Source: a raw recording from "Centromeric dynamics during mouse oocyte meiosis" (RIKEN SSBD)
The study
The collection holds confocal time-lapses on SUMO, PIAS ligases, Sgo2 and PP2A at centromeres, and on centromeric cohesion, in mouse oocytes.

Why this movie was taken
It is one of several recordings with this caption; the record also lists Sgo2+/+ oocytes expressing mNeonGreen-CENP-C without PIAS1. The purpose is not stated; the fusion presumably directs the SUMO ligase PIAS1 to kinetochores through CENP-C. The oocyte is Sgo2-/- and expresses mNeonGreen-PIAS1-CENP-C. Left panel: fluorescence, green the fusion, magenta unnamed for this set but probably H2B-mCherry (chromosomes); maximum projection of 21 planes 1.2 µm apart, so depth is lost and objects can overlap. Right panel: transmitted light, middle plane only. Field 30 µm, 0.068 µm per pixel. 398 frames, about 1.81 min apart, 0 to 717.2 min; 16 missing frames are black. The meiotic stage at the start and any treatment are not recorded. Whole-field jumps are probably microscope re-centring. Images are smoothed, gamma 0.8, with fixed contrast per channel; a weak channel may show mostly background, and bleaching is uncorrected.

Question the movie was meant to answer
In an Sgo2-/- oocyte expressing PIAS1-CENP-C, where is the fusion seen over time, and how do the chromosomes behave?

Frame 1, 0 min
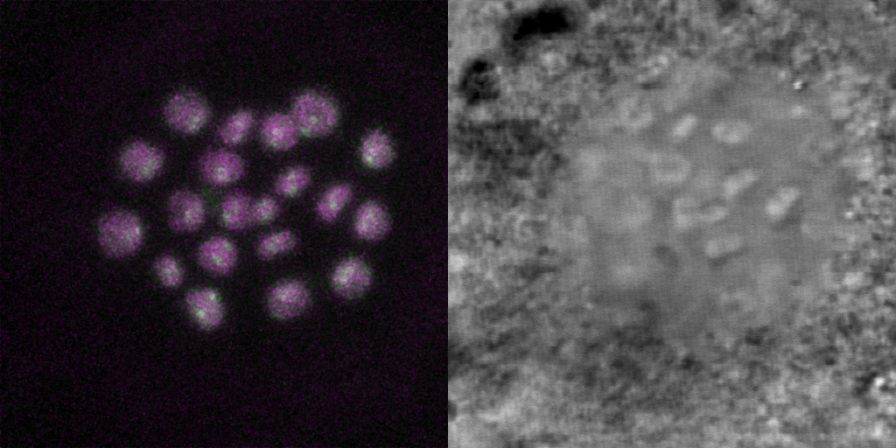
This is a mouse oocyte in meiosis. In normal meiosis I, spindle microtubules pull homologous chromosomes apart while sister chromatids stay joined at their centromeres. Shugoshin-2 (Sgo2) brings the phosphatase PP2A there to shield the cohesin subunit Rec8 from separase. This oocyte lacks Sgo2; in earlier Sgo2 knockouts, homologs still separate but sisters fall apart once separase acts at anaphase I (PMC5612927). CENP-C anchors inner kinetochores; fusing it to PIAS1 presumably holds this SUMO ligase there, testing how forced local ligase activity affects chromosome behaviour without Sgo2.

The chromosomes are already condensed and separate. I count about 20 bodies, matching the 20 bivalents of meiosis I; 20 sister pairs in meiosis II would give the same count, but would be unexpected without Sgo2. They lie spread within an organelle-poor zone with no visible nucleolus or sharp nuclear rim, so the germinal vesicle has probably broken down and a spindle may occupy the zone. The scattered arrangement fits prometaphase or a plate seen roughly end-on; the projection cannot separate these. Only some chromosomes are sharp in transmitted light, so they lie at different depths. The fusion already forms small foci on most bodies, over a weaker signal along the whole chromosome. The foci are not clearly paired at opposite ends, as expected of compact bivalents that are not yet stretched across a spindle.

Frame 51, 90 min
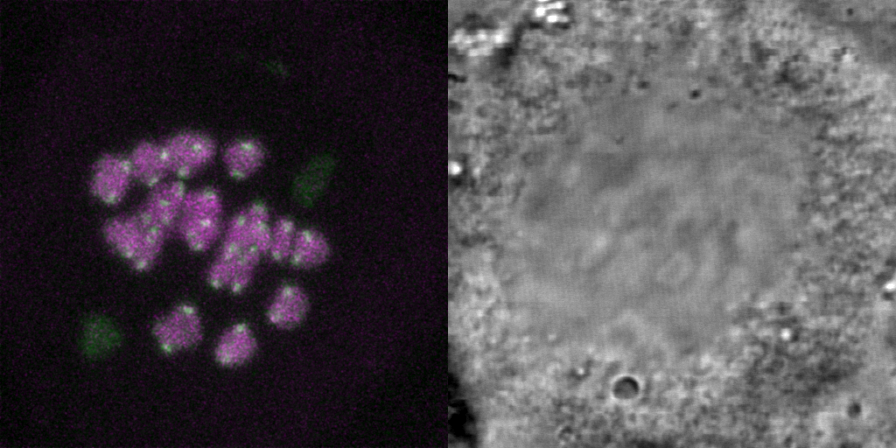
Through the first hour the chromosomes keep nearly the same neighbours in an open array. They then rearrange between about 60 and 90 min, crowding into overlapping groups with a few still outlying, as a spindle probably becomes bipolar around them. The fusion also forms diffuse patches off the chromosomes. Early patches lie among the bivalents; between about 63 and 90 min two of them move out from roughly 7 to 18 µm apart, ending on either side of the chromosome group. Mouse oocytes build their two poles by regrouping many acentriolar microtubule-organising centres (PMC4501430), so the patches probably mark forming poles, although no microtubule or pole marker proves it. Similar patches flank the plate in this dataset's Sgo2+/+ oocyte expressing CENP-C alone, so they do not depend on PIAS1.

This faster movement probably reflects stronger microtubule pushing and pulling in prometaphase I, and makes an end-on metaphase plate at the start less likely. The kinetochore foci meanwhile become easier to see, many at the ends of stretched bodies, the pattern expected when homologous kinetochores are drawn toward opposite poles. Their contrast rises only by about a third, so stretching and reorientation probably contribute as much as any further accumulation. No homologs or sisters have visibly separated; the lower apparent chromosome count is explained by overlap.

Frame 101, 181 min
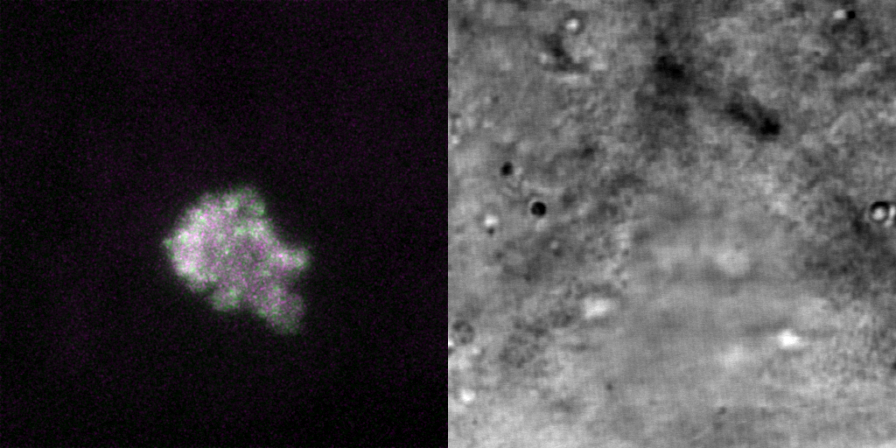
The oocyte goes through anaphase I, and both sets of homologs are seen to separate. By 103 min the bivalents form a plate with sharp kinetochore foci on both faces and the two fusion patches about 24 µm apart beyond them, supporting biorientation and the spindle-pole reading. At 105 min the plate begins to part, at 107 min a gap divides it, and by 112-116 min two sets of roughly parallel bodies lie about 20 µm apart, with foci along their outward faces. The speed, over 2 µm/min at first, and the leading kinetochores fit spindle-driven segregation. One set then moves out of view, leaving the other at one end of the organelle-poor zone by 121 min. The pole patches fade over the same minutes.

From about 108 min the fusion spreads along the chromosome arms; relative to the chromosome label it roughly doubles by 123 min. Falling Cdk1 activity probably drives this, but PIAS1 need not be the cause: in this dataset's Sgo2+/+ oocytes expressing CENP-C alone, the arm signal rises similarly after anaphase I. In chicken cells Cdk1 phosphorylation favours CENP-C binding to CENP-A nucleosomes (PMC8942963), so its loss could loosen the fusion from centromeres. The bodies then clump, as in telophase. The peak brightness near 150 min mainly reflects packing, since the ratio to chromosomes is already level. By 181 min the signal has dimmed, foci remain, and some chromosomes protrude from the clump. Sister chromatids cannot be resolved.

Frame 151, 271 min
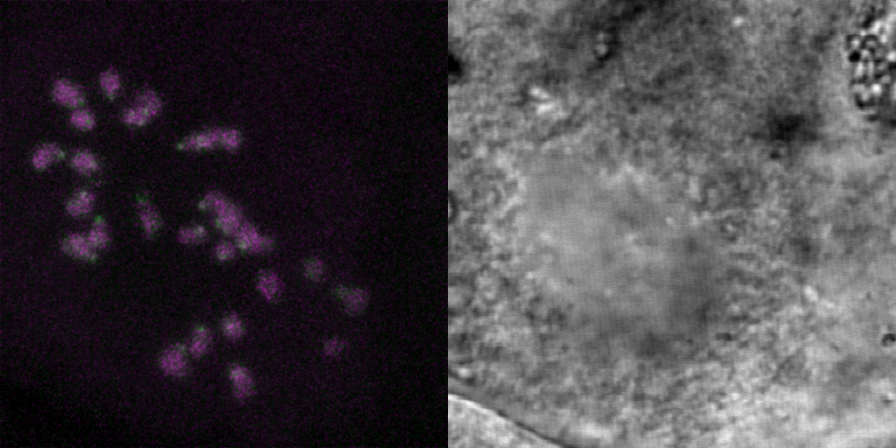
The oocyte has completed meiosis I and entered a meiosis II-like state. A smaller, smooth cell beside it, in view from about 211 to 255 min, holds a second chromosome group, so it is the first polar body with the partner homologs. Its cytoplasm carries diffuse fusion and chromosome label, so its membrane is still intact, and several small bodies lie apart from its main clump.

The oocyte's clump loosens from about 184 min and is well dispersed by 211 min. The fusion on the arms falls back to about its pre-anaphase level relative to chromosomes by 193 min, leaving small foci, so this is release from chromatin and not just less overlap. Rising Cdk1 activity could cause it. Faint diffuse fusion patches reappear among the chromosomes at 208 and around 258-269 min, perhaps as meiosis II spindle poles form.

The sisters apparently come apart as the clump disperses. At 195 min an outlying body resolves into two parallel bodies under 2 µm apart, and at 208-211 min I count roughly 27 to 30 small bodies, more than the 20 sister pairs expected. About 25 are still resolved at 271 min. Many are therefore probably single chromatids, as expected if Rec8 lost its Sgo2-PP2A protection, so PIAS1-CENP-C apparently has not preserved cohesion. They remain scattered to 271 min without forming a plate; single chromatids cannot biorient normally.

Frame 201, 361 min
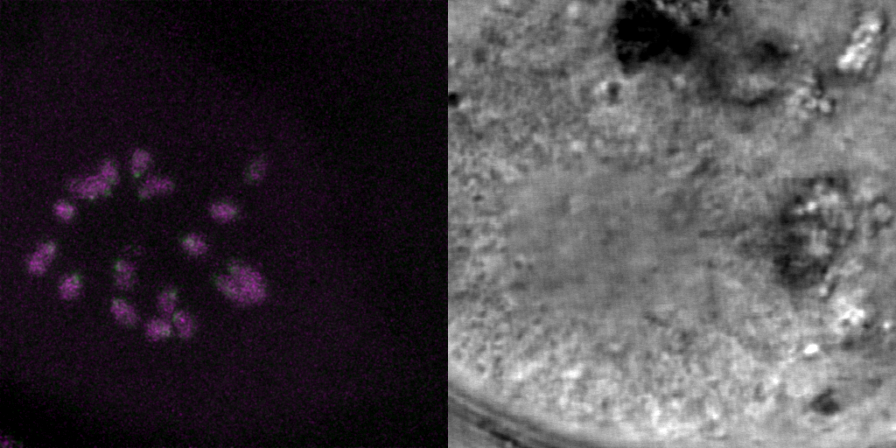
The oocyte stays in its meiosis II-like state with condensed chromosomes that keep moving but never settle into a plate. Their grouping changes between successive views: at 302 min two stretched bodies lie well away from the main group, whereas by 347-361 min most chromosomes form a loose ring around the interior of the organelle-poor zone. Whole-field shifts account for displacement of the group, but not for these changed neighbours.

PIAS1-CENP-C remains in small foci, often at one end of a body. At 302 min the outlying bodies carry a focus at the end facing the zone, and at 361 min several foci face the ring's centre. This fits single, telocentric mouse chromatids whose kinetochores are pulled toward the spindle while their arms trail outward. A spindle seen end-on, or a monopolar one, could produce the ring. I resolve fewer bodies than at 271 min, probably through overlap and some leaving the imaged volume. No anaphase II is visible, and the fusion does not spread back along the arms.

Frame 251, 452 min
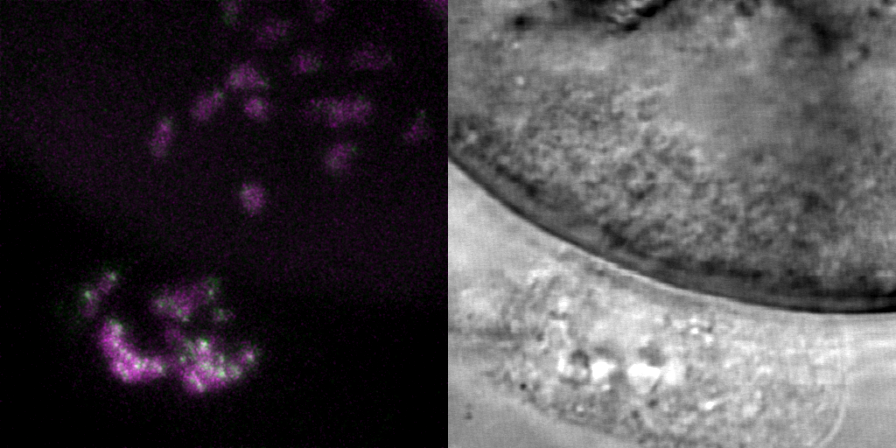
The oocyte remains in its meiosis II-like state, with condensed chromosomes still being moved but not aligned. The ring of 361 min persists to about 374 min. It then flattens and is partly cut off by the field edge, but an arc of chromatids bordering the organelle-poor zone is still visible from 379 to about 390 min. The ring therefore lasts at least half an hour, consistent with a spindle occupying the zone while single chromatids are held or pushed at its margin. Neighbours keep changing through 421, 437 and 452 min, when no ring is seen. Microtubules probably still pull on single chromatids that have no sister to balance the force. Part of the group lies outside the field, so a count is unreliable, but I see no anaphase II or return of PIAS1-CENP-C along the arms.

The polar body, fully in view again from about 380 min, has probably died. It is now flattened and granular with a ragged outline, and its cytoplasm has lost the diffuse fusion and chromosome label it held at 211-255 min, which points to a leaky membrane. Its chromosomes form a few compact masses whose shape hardly changes to 452 min, as expected without living cytoplasm or a working spindle. Many fusion foci still stud these masses, so PIAS1-CENP-C stays bound to dead chromosomes. Close packing and less overlying cytoplasm could make them look brighter than the oocyte's.

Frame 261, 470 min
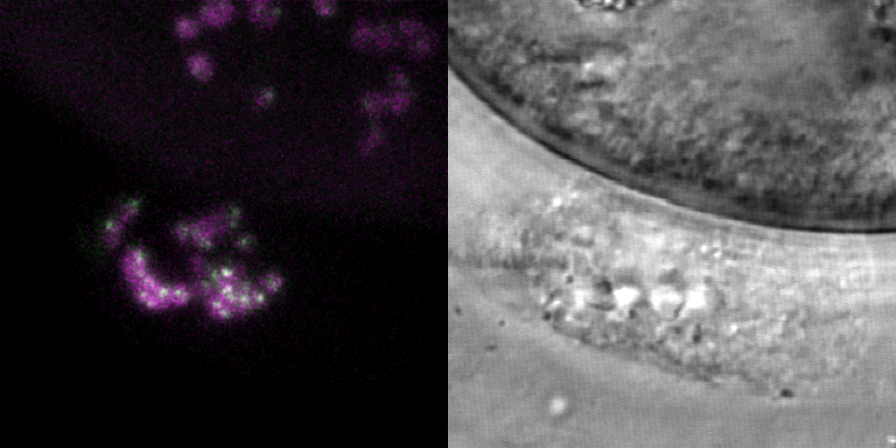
The oocyte's chromosomes keep moving without reaching alignment, and the polar body's chromosomes stay fixed. The polar body's chromosome masses hold their shape and foci, so they serve as an internal reference. Measured against them, the oocyte's bodies move even between views two to three minutes apart. At 461 min more than 20 small, separate bodies spread toward the polar-body side. At 464 min fewer are visible, some in two crowded groups, and by 466 and 470 min they are arranged differently again. Microtubule-driven movement of unpaired chromatids remains the likeliest cause, although stirring by the cytoplasm could add to it.

The transmitted-light view shows that the focal plane also shifts, so bodies may enter or leave the imaged depth. Some neighbour changes I reported earlier may therefore be partly a depth effect.

PIAS1-CENP-C remains as faint foci on some of the oocyte's bodies, without spreading along the arms. No plate, anaphase II or decondensation appears, consistent with continued meiotic arrest.

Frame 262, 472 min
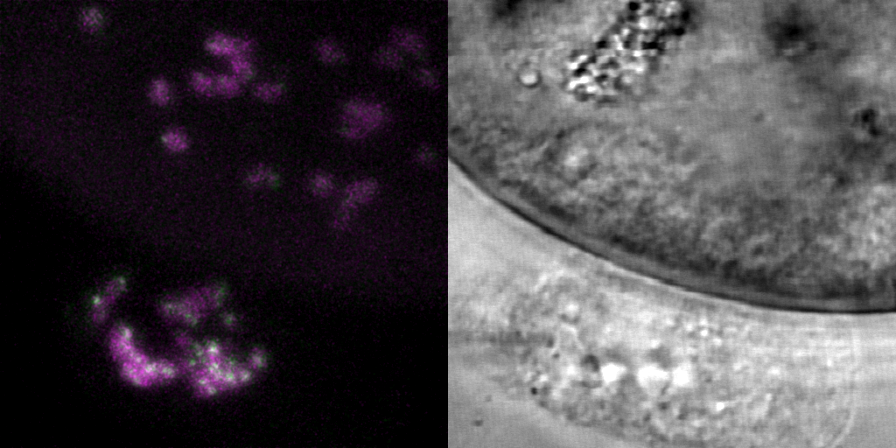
The oocyte's chromatids are still being moved individually without aligning, but over these two minutes the movement is modest. Measured against the polar body's unchanged masses, most bodies seen at 470 min can be matched and keep their neighbours. A few shift by about a micrometre, and the group nearest the polar body moves and changes shape by up to roughly two. This local, uneven motion fits microtubule forces on unpaired chromatids better than drift of the whole group, though cytoplasmic flow remains possible.

The whole field has jumped by about 5 µm, bringing more of the oocyte into view. The low number of bodies at 470 min therefore partly reflected chromosomes outside the field, not just depth. They are now seen scattered over more than 20 µm, far wider than a normal metaphase II plate. PIAS1-CENP-C remains as faint foci on a few of them and brighter foci on the polar body's masses. No plate or anaphase II is visible.

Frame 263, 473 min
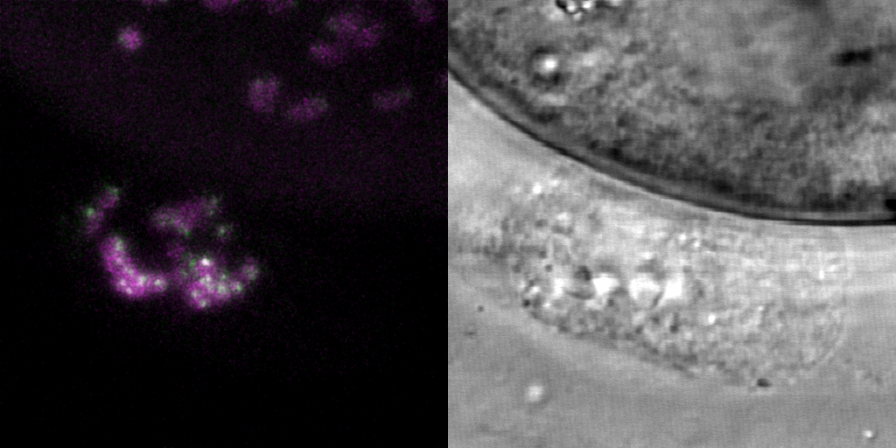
The oocyte's chromatids are still moving independently without aligning, now over less than two minutes. The polar body's masses keep their shape and spacing, so they again give a reference through a whole-field jump of about 6 µm. Relative to them, several oocyte bodies can be matched within about 1 µm. A small isolated body on the near side of the group appears to have moved 2-3 µm, and the body at one end of the row nearest the polar body now lies about as far from its earlier place, if I have matched them correctly. Such uneven steps still fit microtubule forces on unpaired chromatids, although cytoplasmic flow and a slight focus change could contribute.

Fewer oocyte bodies are visible mainly because the jump has put much of the group outside the field, so this is not chromosome loss or clustering. PIAS1-CENP-C remains faint on the oocyte's chromatids and in distinct foci on the polar body's masses. I see no anaphase II or decondensation.

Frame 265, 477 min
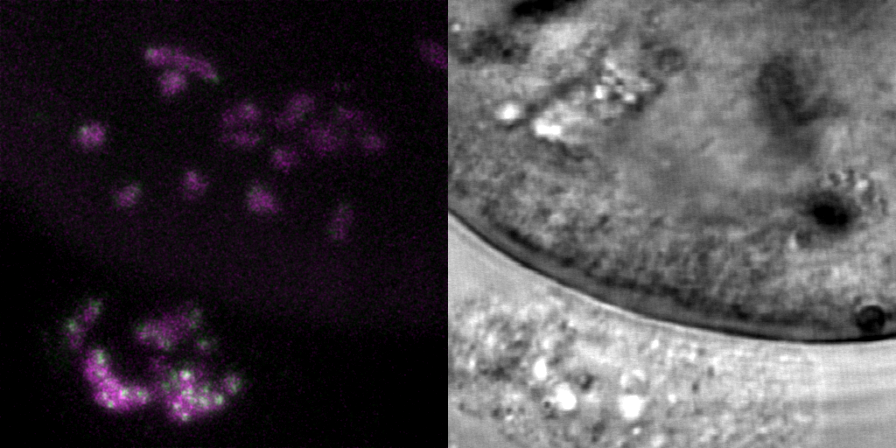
The oocyte's chromatids are still being moved one by one, without gathering into a plate. The polar body's masses again keep their shape and foci, giving a reference through a field jump of about 8 µm. Against them, several oocyte bodies can be followed and move in uneven steps. An isolated outer body shifts about 2 µm by 475 min and then almost stops. Two bodies near the polar body hardly move at first, then shift about 2 µm by 477 min. These stop-start, unsynchronised movements argue against simple drift and fit microtubules gripping and releasing unpaired chromatids, though local cytoplasmic flow remains possible.

One elongated body cannot be matched after 475 min, and another body appears nearer the polar body. That may be one fast move, or a change in imaged depth, since the focal plane also shifts. The extra bodies at 477 min mostly reflect more oocyte in view. PIAS1-CENP-C remains in faint foci, and I see no anaphase II.

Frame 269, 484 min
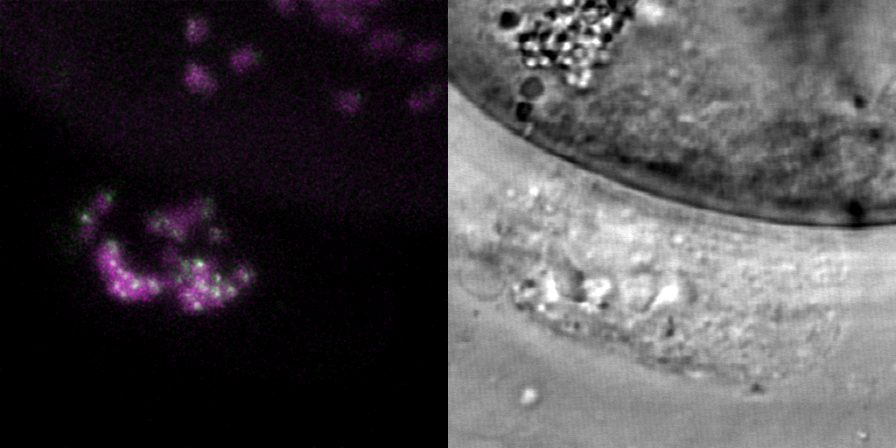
The oocyte's chromatids are still being moved separately, and one now travels persistently instead of in stop-start steps. Measured against the polar body's unchanged masses, a likely match for the outermost chromatid moves outward about 5 µm from 477 to 482 min, roughly 1 µm/min. In the row nearest the polar body, two bodies about 4-5 µm apart come to about 2 µm by 481 min, stay close at 482, then lie about 3 µm apart at 484. They probably met by chance, with no cohesion formed between them.

A nearby organelle cluster shifts only about 1 µm between 479 and 482 min, so bulk flow alone explains this poorly and microtubule forces remain likelier, although the cluster is seen in one plane only. The inner group crowds together by 481-482 min but is not clearly a plate. By 484 min a total field jump of nearly 8 µm has cut off much of it. PIAS1-CENP-C foci remain, without anaphase II.

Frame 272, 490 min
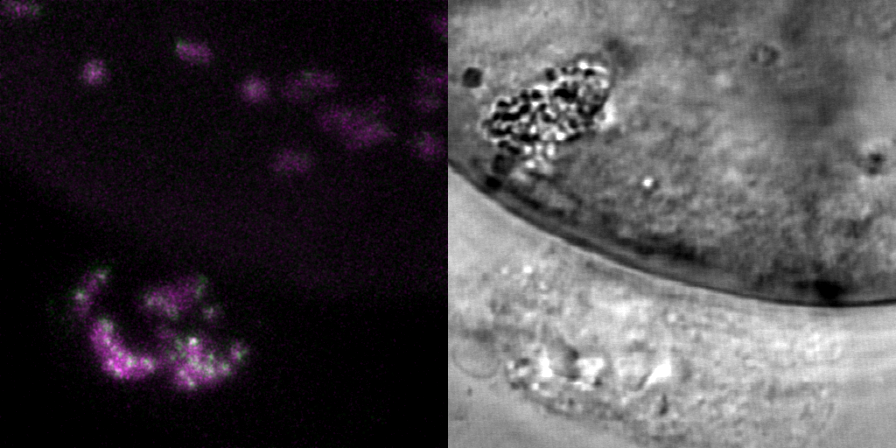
The oocyte's chromatids still rearrange unevenly without aligning, but the nearby cytoplasm now moves too. Measured against the polar body's unchanged masses, one chromatid near the oocyte's edge stays within about 0.5 µm from 484 to 486 min. Its neighbours leave their places; if matched correctly, several move 3-5 µm inward. Organelles beside the cortex hardly shift meanwhile, so flow there does not explain this step. Microtubule forces remain likelier, although the focal plane also changes and some bodies may simply have left the imaged depth.

By 490 min the stationary chromatid's place is empty and the bodies are too rearranged to match securely. Nearby vesicles and the organelle cluster have shifted about 2 µm, and a dark spot at the cortex over 1 µm in the same direction, so the oocyte has probably turned or its periphery flowed. The polar body is therefore an imperfect reference for chromosome movement alone. An elongated body carries PIAS1-CENP-C at one end, as expected for a telocentric chromatid. No plate or anaphase II is visible.

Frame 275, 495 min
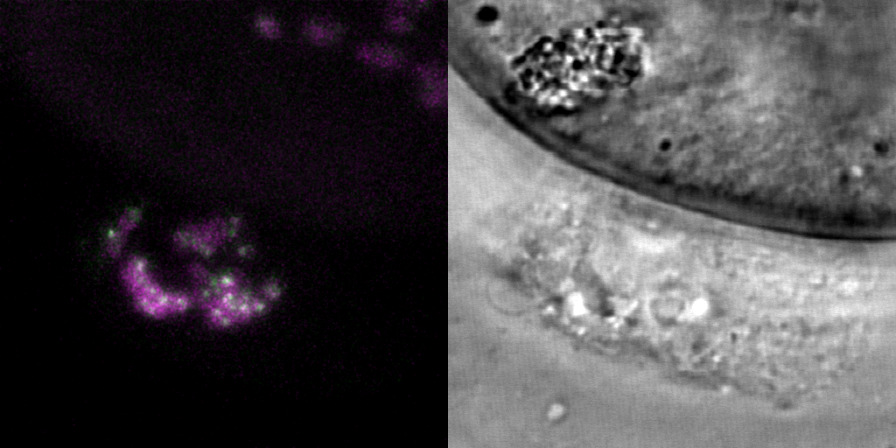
The oocyte's chromatids still move unevenly without aligning, but this interval is quieter than the last. Against the polar body's unchanged masses, two bodies in the row facing it hold their places to within about 1 µm, one of them from 490 min and the other from 491. The row's end body also barely moves until 493 min, then shifts nearly 2 µm outward by 495. An outer body moves about 3 µm toward the cortex by 491 min while its neighbour moves only about 1 µm. Such pauses and single steps fit microtubules intermittently gripping unpaired chromatids.

The body nearest the polar body has left its place by 491 min; it may have joined the crowded inner group or left the imaged depth. Meanwhile the organelle cluster stays within roughly 1 µm and the cortical spot, seen again at 493 min, has hardly moved. The turning or flow suggested at 490 min has therefore not continued.

The smaller number of bodies at 495 min mainly reflects a field jump of about 4-5 µm. PIAS1-CENP-C remains in clear foci on the polar body's masses but is barely detectable on the oocyte's chromatids. No anaphase II is visible.

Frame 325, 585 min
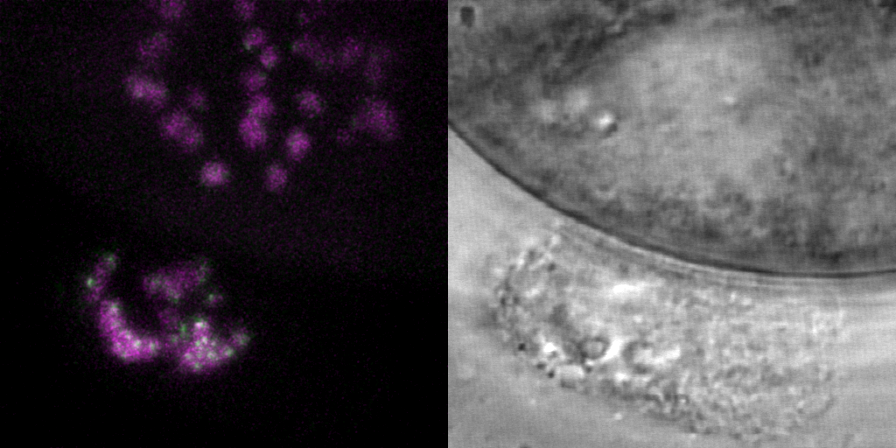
The oocyte remains in its meiosis II-like state, with unaligned chromatids now sitting nearer the cortex beside the polar body. Against the polar body's unchanged masses, the organelle cluster shifts about 5 µm along the cortex by 509 min and roughly 9 µm by 526, so the turning or flow I thought had stopped by 495 resumes. This probably helps carry the chromatids across. From 555 to 571 min, however, two dark inclusions at the cortex hardly move while the chromatids rearrange and their leading edge advances about 3 µm, so turning alone is insufficient; microtubule forces or deeper flow probably contribute.

By 585 min about 20 bodies, spread over some 18 µm, occupy the organelle-poor zone, the nearest about 5 µm from the cortex. The extra bodies have mostly entered view. A short central file has many bodies on either side, so it is no plate. PIAS1-CENP-C stays in faint foci, and neither anaphase II nor decondensation appears, consistent with continued arrest.

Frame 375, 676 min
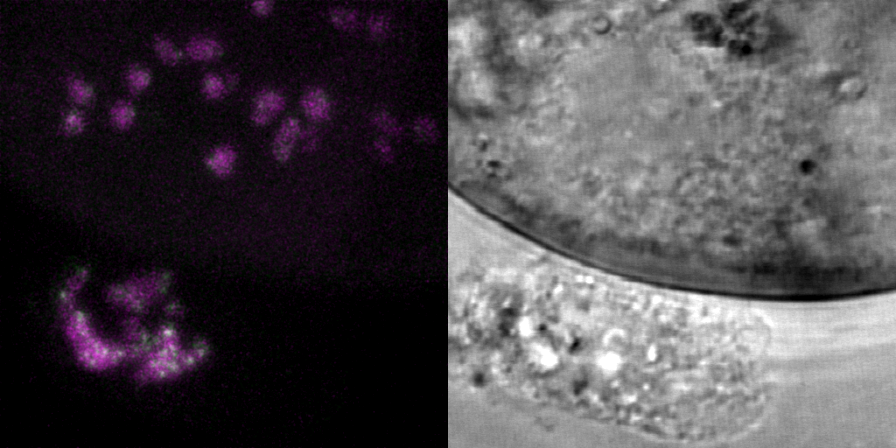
The oocyte remains in its meiosis II-like state, still moving its chromatids without aligning them, and their approach to the cortex reverses. The nearest chromatid's centre lies about 4 µm from the cortex at 638-645 min, roughly 6 µm at 661 and about 7 µm at 672-676. A dark inclusion, if the same one, also moves some 5 µm inward and along the cortex, so flow or turning probably contributes, though the focal plane shifts too.

At 645 min over 20 bodies form a loose ring around the organelle-poor zone, with several inside it. It has opened by 661 min and leaves scattered bodies by 676. The ring's return suggests that a disorganised spindle still occupies the zone, pulling single chromatids toward its edge, but microtubules are unseen. A crowded cluster at 661 min also disperses.

PIAS1-CENP-C stays faint on the oocyte's chromatids and focal on the polar body's masses. I see no anaphase II or decondensation.

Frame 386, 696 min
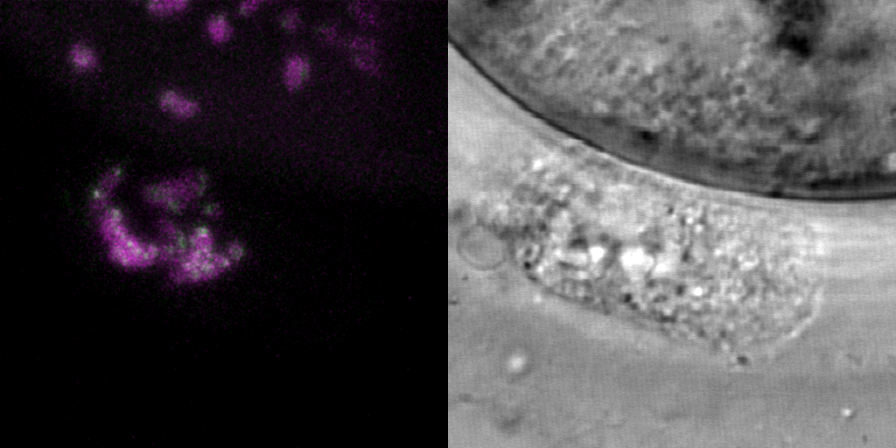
The oocyte stays in its meiosis II-like state, and its unaligned chromatids approach the cortex again. Against the polar body's unchanged masses, most matched bodies hold their places within about 1 µm until 679 min. By 683 several have shifted 2-3 µm toward the polar body, while the organelle cluster moves about 2 µm the same way and continues later. Cytoplasmic flow or turning therefore probably carries much of this step. Neighbours also rearrange, consistent with added microtubule forces on single chromatids.

One body's centre lies about 5 µm from the cortex at 683 min and 3.5 µm at 686. If correctly matched, it is within 1 µm of its 686 place at 696, with an excursion of nearly 2 µm at 694; it is not seen at 692 when the focal plane shifts. The retreat I reported at 676 min was therefore temporary and may partly have been a depth effect.

A field jump of nearly 8 µm explains the few bodies at 696 min. PIAS1-CENP-C stays faint on them and focal on the polar body's masses. No plate, anaphase II or decondensation is visible.

